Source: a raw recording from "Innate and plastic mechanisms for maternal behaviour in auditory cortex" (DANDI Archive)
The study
The authors image excitatory or inhibitory neurons in the auditory cortex of female mice while playing pure tones, recorded pup distress calls, or calls morphed to be faster or slower. They ask how much of the cortex's sensitivity to pup calls is innate and how experience with pups and oxytocin shape it.

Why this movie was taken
It is one of many recordings across mice, cell types and sound sets, and was not chosen for what it shows. EV40 is a virgin female (C57BL/6) co-housed with a mother and litter; left auditory cortex, in vivo. Prototypical calls (most common interval between syllables; files 71b, j6a, 61f) were played, but sound times are not stored. The single grey panel shows a calcium indicator (type not recorded) in inhibitory neurons; a cell brightens as calcium rises with firing. The clip covers 58.11 s (228 frames, about 0.26 s apart), an excerpt from raw frames 76-309 of 1220. Each frame is a running mean of 7 frames (1.8 s) with spatial smoothing, so brief events are blurred; fine flicker is photon noise. Contrast is fixed; motion and bleaching are uncorrected. Scale and orientation are not recorded.

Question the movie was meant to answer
Do inhibitory neurons of a pup-experienced female change their calcium signal while prototypical pup calls are played, and if so, which cells and how?

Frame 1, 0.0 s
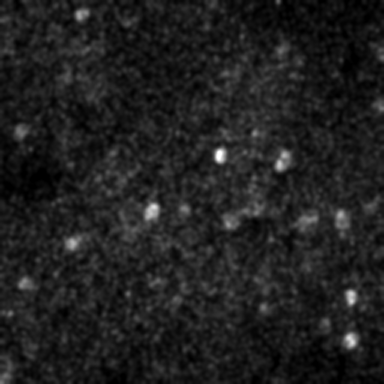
Inhibitory neurons of the left auditory cortex are scattered singly through tissue made mostly of unlabelled excitatory cells, which fits roughly a dozen well-separated labelled somata here against a dim background. In other work, cortical interneurons make up about a fifth or less of neurons and release GABA onto nearby pyramidal cells and each other, setting the gain and timing of sound responses. Thalamic and local excitatory input makes them spike, voltage-gated channels admit calcium, and the indicator brightens, then fades over hundreds of milliseconds to seconds as calcium is cleared. The recording probes whether calls at the natural syllable rhythm recruit or suppress these cells in a virgin female living with pups.

At this moment the cells differ widely in signal: a few compact somata are strong, including one beside a closely apposed pair of bright bodies, while others barely exceed the surrounding neuropil, which probably contains labelled processes and out-of-focus cells. Dark patches lacking signal may be blood vessels. One frame cannot separate ongoing firing from high indicator expression, strong resting calcium or better focus, so these levels serve as each cell's starting reference. Which subtypes (parvalbumin, somatostatin, VIP) are present is unknown.

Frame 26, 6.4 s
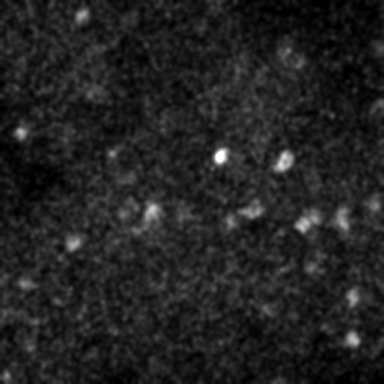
The inhibitory cells are changing calcium individually rather than as one pool. The bright cell left of centre climbs over the first 2 s, stays high to about 4.4 s, then falls below its starting level by 6.4 s, consistent with a bout of spiking followed by calcium clearance. The compact central cell does nearly the reverse: it dips around 2–3 s and is strong again by 5.4–6.4 s. The cluster to the right of centre stays dim until about 4.4 s, then brightens, while the upper of the two lower-right cells loses signal early and only partly recovers.

Such staggered, opposite changes probably reflect different excitatory drive, and perhaps inhibition between interneurons, though a slight focus shift could also raise some cells and lower others. Without sound times, none can be called a pup-call response. The supposed pair of bodies now looks more like one soma with a dim centre, probably a nucleus excluding the indicator.

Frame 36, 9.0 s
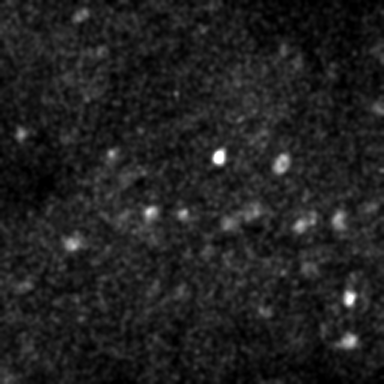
The upper of the two lower-right inhibitory neurons now takes up calcium strongly, most likely because it fires a burst. Its soma climbs from a weak signal at 6.4 s to very bright by 7.7 s, holds through about 8.4 s and is only slightly lower at 9.0 s. The running mean stretches the onset, so the true rise could be faster. Its lower neighbour changes much less, which argues against a focus shift as the only cause.

The burst is not fully private, however. The diffuse tissue signal around the cells, probably labelled processes and out-of-focus cells, also rises by very roughly a tenth to a quarter to a peak near 7.2–7.7 s and falls back by 9.0 s. The upper-left and far-left upper somata and the irregular pair below the central neuron brighten and fade with it. A brief shared drive would do this, but the tissue also shifts sideways as the signal falls, so a depth change could contribute. A small soma just right of the left-of-centre cell emerges by about 8.2 s and persists, while the ring-shaped soma dims. The central cell stays near the display maximum, which could hide changes in its firing.

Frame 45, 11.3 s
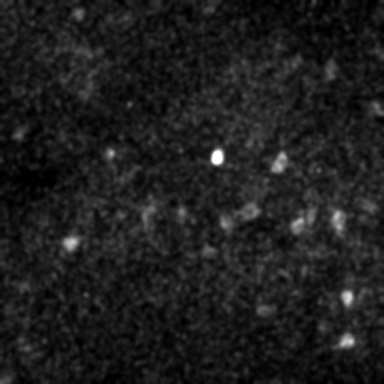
Calcium probably falls in the upper lower-right inhibitory neuron after its burst. Its soma stays very bright to about 9.2 s, drops mostly by 10.2 s, then partly recovers by 11.3 s, as clearance followed by renewed spiking would produce. The bright left-of-centre cell and its small right-hand neighbour lose signal over nearly the same second and remain weak, while the lower-right neighbour, the far-left lower cell and the central cell (still at the display maximum) hold up.

A shared drop in excitatory drive could explain the parallel declines, but so could tissue movement. Over the same second the left-of-centre soma becomes faint and elongated, the ring-shaped cell narrows, the faint soma above the lower-right pair disappears, and a dim one emerges toward the upper right. This suggests a slightly different depth is being sampled, and it weakens my earlier argument from the steady lower neighbour, since somata centred at different depths need not dim together. The later partial recovery, with most other outlines stable, fits activity better.

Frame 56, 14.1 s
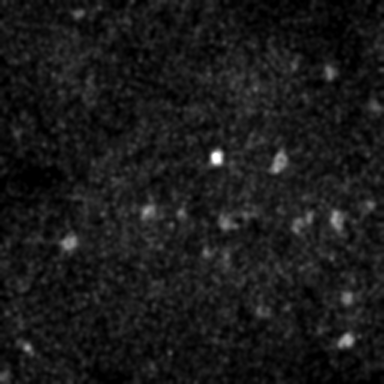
The upper lower-right inhibitory neuron completes a second calcium rise and fall, which supports repeated bursts of firing over a single long event. Its soma climbs from 11.3 s to a peak near 12.3 s, about 4 s after the first bout, then falls steadily to a weak signal by 13.6–14.1 s, as expected when spiking slows and calcium is pumped out. Its lower neighbour stays bright throughout. A repeated sound could drive such recurrence, but so could spontaneous firing.

The left member of the adjacent pair right of centre also holds its signal until about 12.8 s, then dims, so its decline partly overlaps that of the bursting cell.

A changing depth probably explains much of the rest: the left-of-centre soma becomes rounder and brighter, the right-hand cell of the pair below the central neuron breaks up and fades, the small cell at far left disappears, and another emerges at lower left. These gains and losses therefore cannot be read as activity alone.

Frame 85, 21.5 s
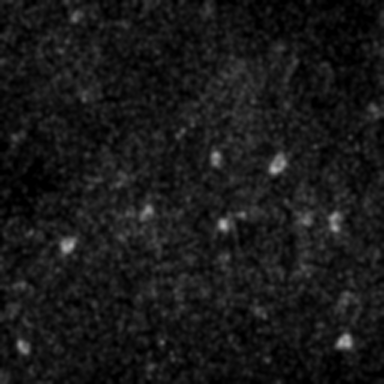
The compact central inhibitory neuron loses most of its calcium signal, probably because a long period of firing slows and calcium is cleared. Its soma leaves the display maximum between 14.1 and 16.6 s, reaches its weakest near 18.9 s, recovers slightly at 20.2 s and dims again. The nearby ring-shaped neuron holds or gains signal, so the fall is not general bleaching or a field-wide loss. The central soma also turns from round to elongated, however, so a depth change could account for part of the drop.

The upper lower-right neuron has only modest rises near 16.6 and 20.2 s, without repeating its earlier bursts. By 21.5 s it is a faint, broader outline, which points to movement as well as lower calcium. The upper-right cell fades gradually, and the left cell below the central neuron becomes compact and brighter, both similarly ambiguous. The far-left lower cell and the lowest right-hand cell stay strong, showing no shared network-wide change.

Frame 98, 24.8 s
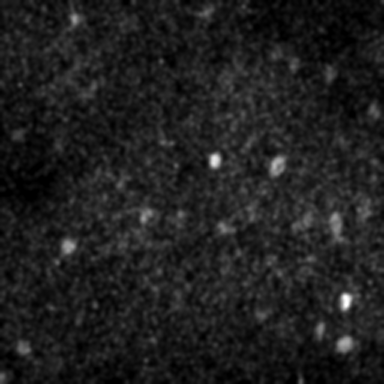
Two separated inhibitory neurons gain calcium together, the first near-synchronous rise in this clip, which suggests renewed firing under shared drive, though a depth shift probably contributes. The upper lower-right neuron goes from a faint, broad outline to a compact soma by about 23.0 s, then climbs steeply to very bright at 24.8 s. The central neuron stays weak until about 23.0 s and brightens mostly over the last second.

The rise is also partly shared by the tissue around them. From about 24 s the diffuse signal between the cells climbs by roughly a fifth, and the upper-left soma brightens, but the upper lower-right neuron starts about a second earlier and rises far more. The ring-shaped and lowest right-hand neurons keep similar signal, so only some somata take part. Movement cannot be dismissed: the central soma becomes rounder as it brightens, reversing its earlier elongation, which strengthens the case that depth contributed to its long decline. A small soma also emerges left of the lower-right pair, faint ones appear toward the upper right, and the left cell below the central neuron fades and loses its compact shape. The steep late increase in the two cells fits spiking better than the gradual outline changes do, but without sound times it cannot be tied to a call.

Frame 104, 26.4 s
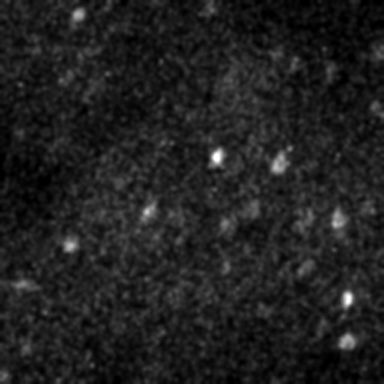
The two inhibitory neurons that brightened together now part slightly, though both probably still hold high calcium from continued or recent firing. The central neuron gains signal until about 25.6–26 s and stays near the display maximum. The upper lower-right neuron peaks near 25.6 s, then narrows and weakens slightly by 26.4 s, which fits early calcium clearance or a shallower cut through its soma.

A fainter, broader brightening accompanies them: the diffuse signal between the cells reaches its highest level near 25.6–26 s, roughly a third above its level at 21.5 s. This may be calcium in many unresolved processes under a change of brain state, or a depth shift bringing more labelled tissue into the plane. Movement is evident, since the cells shift slightly in a common direction while their profiles change: the ring-shaped neuron loses its dim nuclear centre and gains a small spot beside it, perhaps a process, and the elongated right-hand cell contracts to a compact, pointed body. The small soma left of the lower-right pair and the lower-left cell fade, while a faint soma above that pair reappears and the upper-left cell becomes rounder and brighter. The left-of-centre neuron and a flat profile near the left edge begin to brighten toward 26.4 s, but their changing outlines make activity alone uncertain.

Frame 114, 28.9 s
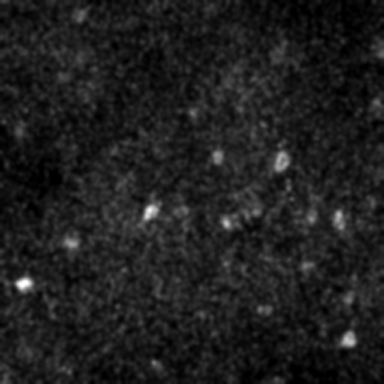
The two inhibitory neurons that rose together now lose calcium together, most simply because their shared bout of firing ends and calcium is pumped out. The upper lower-right neuron drops most of its signal by 27.6 s and is faint by 28.9 s. The central neuron keeps a similar compact outline but declines more gradually over about 2 s, which may reflect slower clearance or a firing bout that tapers off.

A different neuron, near the left edge below the other left-side cells, then takes up calcium. Its flattened profile becomes compact by about 28.2 s, and its signal climbs steeply to very bright by 28.9 s. The change in outline means better focus contributes, but the late surge fits spiking. The left-of-centre neuron and the left cell below the central one brighten more slowly, so activity passes between individual cells rather than falling everywhere.

The ring-shaped neuron regains its dim nuclear centre and the upper-left cell fades, signs that the sampled depth is still shifting.

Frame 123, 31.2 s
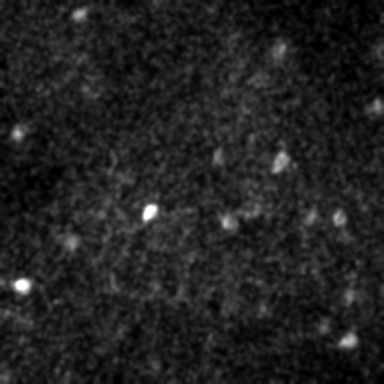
Two inhibitory neurons on the left now hold high calcium together, probably from sustained firing. The cell near the left edge keeps the surge it began before 28.9 s and stays at the display maximum through 31.2 s, so further rise or early decay there is hidden. The left-of-centre neuron climbs more gradually over about 2 s until its whole soma saturates, as accumulating calcium from repeated spikes would do. A thin strand running from it toward lower left, clearest from about 30.2 s, is probably a neurite, either filling with calcium or entering the focal plane.

The central neuron continues to dim and turns narrow, so clearance and a changing depth both plausibly contribute. Depth is clearly still shifting: the ring-shaped neuron loses its dim nuclear centre while the right-hand cell rounds up and gains one, and somata at far left, upper left and upper right emerge gradually. Those gains are weak evidence for recruitment.

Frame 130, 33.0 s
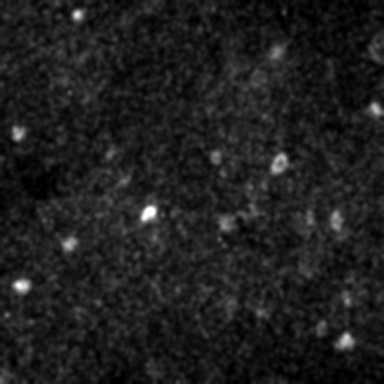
The inhibitory neuron near the left edge begins to lose calcium while the left-of-centre neuron stays high, so their overlapping activity probably ends at different times. The left-edge soma remains saturated until about 32.3 s, then shrinks and dims through 33.0 s while keeping its place, as early clearance after slowed firing would produce. The left-of-centre soma is still at the display maximum and contracts only slightly by 33.0 s, so continued spiking and a slow, hidden decay cannot be told apart.

The strand beside it fades while its soma stays bright, which favours a neurite leaving the focal plane over one changing its calcium. Depth is shifting elsewhere too: the ring-shaped neuron regains its dim nuclear centre, the right-hand cell loses its own and elongates, and the left cell below the central neuron becomes diffuse. The soma between the two bright left-side neurons gradually grows more compact and brighter, probably through better focus, though modest activity is possible.

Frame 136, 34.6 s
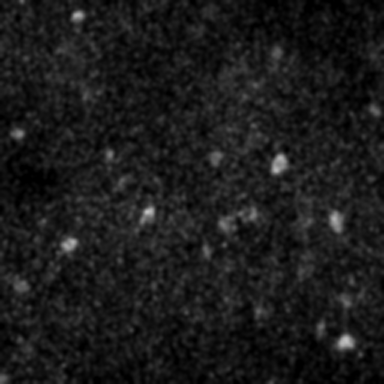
The calcium bouts of the two left-side inhibitory neurons now both wind down, most simply because firing slows and calcium is pumped out. The left-edge soma fades steadily from 33.0 s to a faint outline by 34.6 s. The left-of-centre neuron is still near the display maximum at 33.3 s, then loses most of its excess signal by about 34.0–34.3 s and falls more slowly afterwards. Its half-decline follows the left-edge cell's by only about 0.3 s, though saturation blurs both starts, so the separate endings I inferred at 33.0 s are less certain.

Their decline is part of a wider one: the diffuse signal between the cells drops by about a fifth between 33.0 and 34.6 s, and the right-edge and far-left upper cells fade over the same time. A shared drive may be ending, or the tissue may be moving to a depth that contains less bright label. The soma between the left pair holds or slightly gains signal, so the loss does not reach every cell. Depth does contribute: the left-of-centre soma narrows as it dims, the ring-shaped neuron's dim nuclear centre fills in, the right-hand cell becomes fuller and brighter, and the right cell of the pair below the central neuron emerges gradually.

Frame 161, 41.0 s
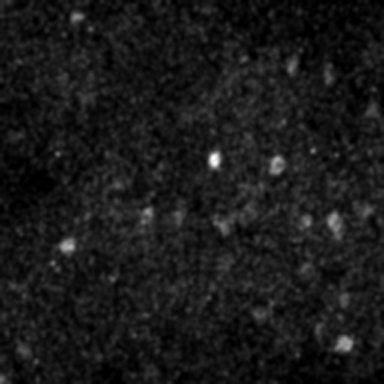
The compact central inhibitory neuron enters another calcium bout, most likely renewed firing after its long decline. Its soma gains a little signal by 36.6 s, slips back by 37.9 s, then climbs steeply from 38.9 s to the display maximum at 39.9 s and is still saturated at 41.0 s. Its profile also tightens, so better focus may explain part of the early gain, but the late surge in an already compact soma fits spiking better. The upper lower-right neuron stays faint this time, so the pair's earlier joint rise does not show fixed coupling.

The left-of-centre and left-edge neurons fade further, consistent with continued clearance, while the soma between them holds its signal.

Slower changes elsewhere point to shifting depth: the ring-shaped neuron regains its dim nuclear centre, the pair below the central cell becomes diffuse, the right-hand cell gains a tail, and two somata emerge toward the upper right. Recruitment of these newly visible cells cannot be inferred.

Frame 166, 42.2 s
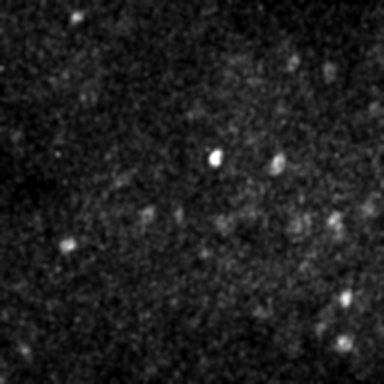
The upper lower-right inhibitory neuron takes up calcium again, most likely from a new burst of firing, while the central neuron remains saturated. Its soma is faint at 41.0 s, gains a little by 41.5 s, then climbs steeply to very bright by 42.0–42.2 s. The running mean alone would stretch an abrupt onset over about this long, so the true rise could be faster. It follows the central cell's steep rise by nearly three seconds, whereas in their joint rise near 24.5 s the two were almost simultaneous, with this neuron slightly ahead. Loosely shared drive or chance overlap therefore fits better than one cell reliably recruiting the other.

Its lower neighbour holds steady and the far-left lower cell changes little, but the diffuse signal between the cells and the upper-left soma also rise over this second, so the burst comes as the wider tissue brightens. Shared activity or a moving focal depth could link them. The surrounding cells now look much as they did at the bouts near 12 and 25 s, so a recurring depth may make this neuron easier to see. Shifting depth probably also explains the small right-hand soma becoming broad and diffuse, and the ring-shaped cell elongating as its dim nuclear centre partly fills.

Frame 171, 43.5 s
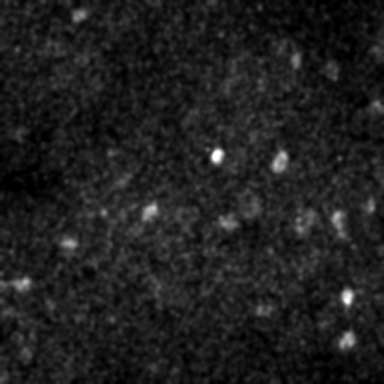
The left-edge and left-of-centre inhibitory neurons regain calcium together, probably through renewed firing, as in their overlapping bout about 15 s earlier. The left-edge soma is barely visible until a faint patch appears at 42.8 s, then climbs steadily to a bright, compact body by 43.5 s, with a thin extension toward the edge that is probably a neurite. The left-of-centre soma gains more modestly, mostly after 43.0 s. Two shared episodes hint at common drive, but returning tissue movement could bring both cells into focus together.

Depth is indeed shifting: the soma between them flattens and dims, the small soma right of the left-of-centre cell disappears, and the ring-shaped neuron regains its dim nuclear centre. The upper lower-right neuron stays very bright, so its bout continues or has yet to clear. The central neuron remains saturated but shrinks slightly by 43.5 s, perhaps early clearance or a shallower cut through its soma.

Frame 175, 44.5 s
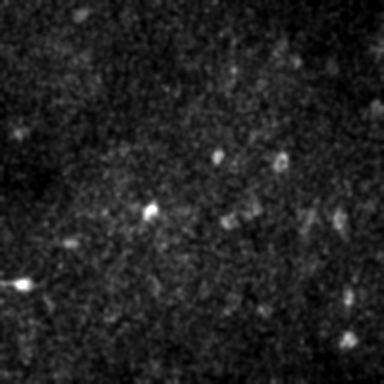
Calcium activity passes from the central and upper lower-right inhibitory neurons to the two on the left, most simply because one pair stops firing as the other continues to fire. The upper lower-right soma dims steadily from 43.5 s and is narrow and moderate by 44.5 s. The central soma leaves saturation around 44.0 s and falls further, supporting early clearance in the last note. Meanwhile the left-edge soma climbs to the display maximum by about 44.3 s and the left-of-centre soma nearly matches it by 44.5 s.

The same handover occurred around 28–29 s, so it may reflect a recurring sequence of drive or inhibition between groups. Recurring movement that tilts or shifts the sampled depth could also favour the left cells over the right ones: the ring-shaped neuron's dim centre sharpens, the soma between the left pair flattens and dims, and the upper-right cells fade. The lower neighbour of the upper lower-right neuron holds its signal, so the loss is not uniform there.

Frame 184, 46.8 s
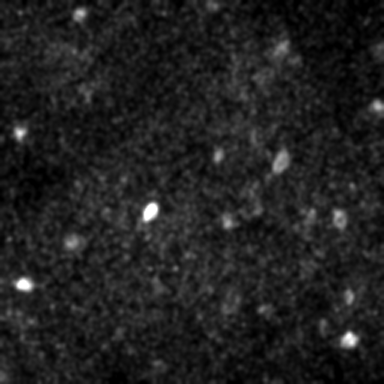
The lowest right-hand inhibitory neuron, bright and fairly even until now, takes up more calcium, probably because it fires strongly. Its signal starts to climb near 45 s, rises by almost half within about a second and reaches the display maximum by 46.6–46.8 s, while its broad outline stays much the same. At 31–33 s, when the surrounding cells looked similar and the left pair was equally saturated, this neuron did not brighten, so a returning focal depth alone does not explain its rise.

The left-of-centre and left-edge neurons keep high calcium, probably through continued firing, while the central neuron stays low after its fall and the upper lower-right neuron starts no new bout. The far-left upper and right-edge somata also brighten from about 45–46 s and the diffuse signal stays raised, so several separated cells are now high together. That would fit shared drive to a subset of interneurons.

Depth still matters: from about 46.1 s the ring-shaped neuron's dim nuclear centre fills, the right-hand cell gains one and the left-edge cell's thin extension vanishes, much as at 31.2 s. Slow recurring movement may therefore produce part of the left pair's co-activation and weakens the circuit sequence I suggested at 44.5 s, without excluding real firing.

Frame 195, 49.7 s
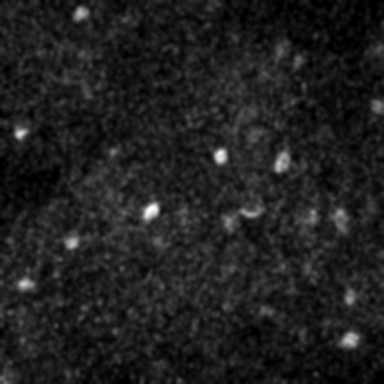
Calcium in the lowest right-hand inhibitory neuron falls back as the central neuron begins to regain it, probably through clearance in one and renewed firing in the other. The lowest right-hand soma stays high to about 47.1 s, then returns close to its usual level by 48.6 s, so its bout lasts only about two seconds. The central soma starts to brighten around 48.5 s and is bright, round and compact by 49.7 s. The left-edge soma stays near the display maximum until about 47.6 s, then falls to a moderate signal; the left-of-centre soma follows with a small loss after about 49 s. The far-left upper cell peaks near 47.6–48.1 s and fades more slowly.

The depth sequence of 31–34 s partly recurs: the ring-shaped neuron's dim centre reappears, the right-hand cell loses its own and elongates, and the soma between the left pair becomes compact. The left pair's decline is therefore again partly explained by movement. The central neuron, however, stayed weak through that earlier sequence, so its present gain favours some real firing, though its rounder profile leaves focus a role. Beside the left cell of the pair below it, a thin crescent sharpens gradually, probably a neurite or the cytoplasmic rim of the right cell entering focus.

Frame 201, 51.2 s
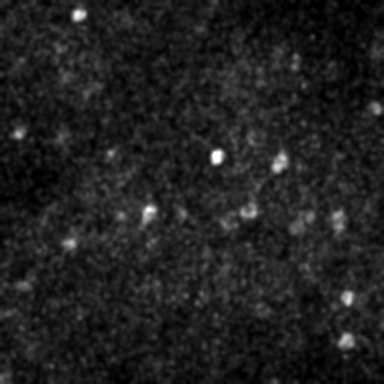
The central and upper lower-right inhibitory neurons now share high calcium again, probably because both resume firing as the left-side bouts end. The central soma continues the gain begun near 48.5 s and reaches the display maximum. The upper lower-right soma goes from dim and elongated to compact and bright, mostly by 50.4 s, trailing the central cell by only about half a second to a second and reaching a lower peak than in its earlier bouts. Meanwhile the left-edge soma fades to a faint outline and the left-of-centre soma dims and narrows to a tapered profile. Recurrence of this left-right alternation fits either loosely shared drive or recurring tissue movement. The upper-left soma also brightens, most steeply near 50.7 s, so a third separated cell joins the rise.

Movement is evident: the right cell of the pair below the central neuron changes from a crescent into a ring around a dim nucleus, so the crescent was its cytoplasmic rim rather than a neurite. Its left partner also gains a dim centre, and a thin strand, probably a neurite, appears between the right cell and the ring-shaped neuron.

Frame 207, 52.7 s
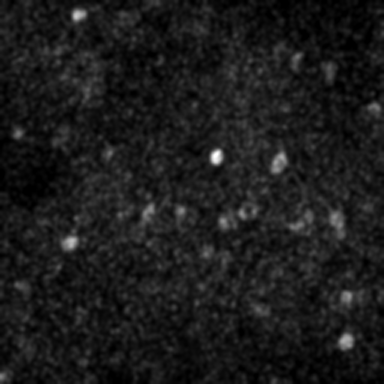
The central inhibitory neuron keeps high calcium while the upper lower-right neuron loses it, so the bouts they shared at 51.2 s end separately, probably because the second cell slows its firing first. The central soma stays compact at the display maximum, which hides whether it still spikes or has begun to clear calcium. The upper lower-right soma dims gradually, mostly after 51.7 s, to a moderate signal, while its lower neighbour holds steady.

The left-of-centre neuron loses signal throughout, falling to a faint, thin profile, as continued clearance and a shallower cut through the soma would both produce.

Depth is still shifting: the right cell of the pair below the central neuron becomes a complete but dimmer ring around its nucleus, its left partner and the soma between the left pair grow more compact and brighter, and the strand toward the ring-shaped neuron vanishes. A faint upper-right soma also emerges, so none of these gains clearly shows recruitment.

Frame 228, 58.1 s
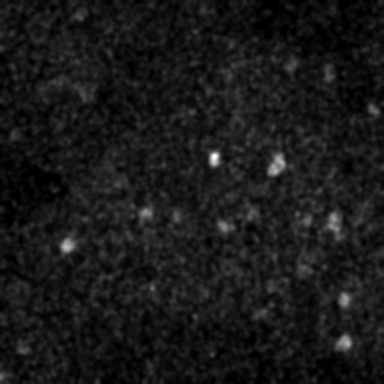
The central inhibitory neuron holds high calcium through most of this interval, probably by continued firing. It stays saturated to about 56.3 s, then narrows and loses signal with its core still close to the display maximum, so early clearance and a shallower cut through the soma both fit. The upper lower-right neuron stays weak, fluctuating without a new burst. The left-of-centre neuron rounds up modestly, while the left-edge cell becomes undetectable.

Depth is still shifting: the right cell of the pair below the central neuron loses its ring by about 54.3 s, the ring-shaped neuron fills and then becomes mottled, and the upper-left soma fades over several seconds as the diffuse signal stays low.

Across the clip, inhibitory cells show individual and partly shared calcium bouts. The best evidence of firing is the steep rises in the central and upper lower-right neurons and the brief rise of the lowest right-hand neuron near 46 s. The left pair, the far-left upper and right-edge cells and the diffuse tissue signal rise together near 31–33 and 46–48 s while the central neuron is low, so a subset is probably recruited or moved into focus together. Without sound times these bouts cannot be separated from spontaneous activity.

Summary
Inhibitory neurons release GABA onto neighbouring cortical cells. When they spike, calcium enters and brightens the indicator, then is pumped out over about a second or more. Here the cells show individual and partly shared bouts. The upper lower-right neuron probably bursts near 7.7 and 12 s. The central neuron loses signal from about 14 to 21 s, and both brighten by 24.8 s, then decline by 28.9 s. The left-edge and left-of-centre neurons are high together around 29–33 s, with the far-left upper and right-edge cells. The central neuron rises steeply at 39–40 s and the upper lower-right neuron at 42 s, before the left group brightens again at 44–49 s. This time the lowest right-hand neuron joins, rising by almost half near 45–46 s and recovering by 48.6 s. The central neuron returns from about 48.5 s and stays high to about 56 s. The diffuse signal between cells is higher, by very roughly a quarter, until about 9 s and near 25–33 and 43–51 s. Soma outlines and tissue position change repeatedly, so a moving focal depth contributes to many of these changes.

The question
The movie answers this only in part. Some inhibitory neurons do change calcium: steep rises are the best evidence, in the upper lower-right neuron (6.4–7.7, 23–24.8 and 41–42.2 s), the central neuron (38.9–39.9 s) and the lowest right-hand neuron (45–46.6 s). The last did not rise at 31–33 s, when the surrounding field looked similar, so depth alone does not explain it. The left pair also changes strongly (26–34 and 43–50 s), with a similar depth sequence in both episodes; the bouts of the upper lower-right neuron also recur with resembling views of the field, so depth limits confidence there too. The far-left lower neuron is not a steady control, since it dims by about a quarter to a third in both left-pair episodes. No brightening includes every cell, but a subset and the diffuse signal rise together. Whether calls caused any of this is not answered, because sound times are missing, and smoothing and saturation hide onsets, brief responses and some decays.

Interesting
The left pair, far-left upper and right-edge cells rise together twice with the diffuse signal while the central neuron is low, and the lowest right-hand cell joins once. In this mouse's recording of the same field during pure tones, the left pair, lowest right-hand and right-edge cells brighten together again, so the grouping is not specific to pup calls. I would guess a change of arousal or body movement, which could both drive a subset of interneurons and shift the tissue. In other work, axial shifts of several microns occur in awake mice, but somata about 10 µm across change relatively little with shifts of a few microns (PMC7318612), which favours some real firing. Confidence is moderate at best; a calcium-independent second label, volumetric imaging and pupil or running records would decide.

The central and upper lower-right neurons overlap near 8, 25, 42 and 51 s, and the burst near 12 s also falls while the central cell is high. The lag is not fixed: the second cell trails by about 1.5, 2.8 and 0.5 s in three overlaps and is slightly ahead near 25 s. Loosely shared drive fits better than one cell triggering the other, and a recurring depth remains possible. Motion-corrected, unsmoothed traces compared with shuffled ones, then paired recordings, would test it.

The lowest right-hand neuron is bright even between bouts. It may fire tonically, express more indicator or have high resting calcium; I cannot choose. Cell-attached recording with subtype labelling would tell.

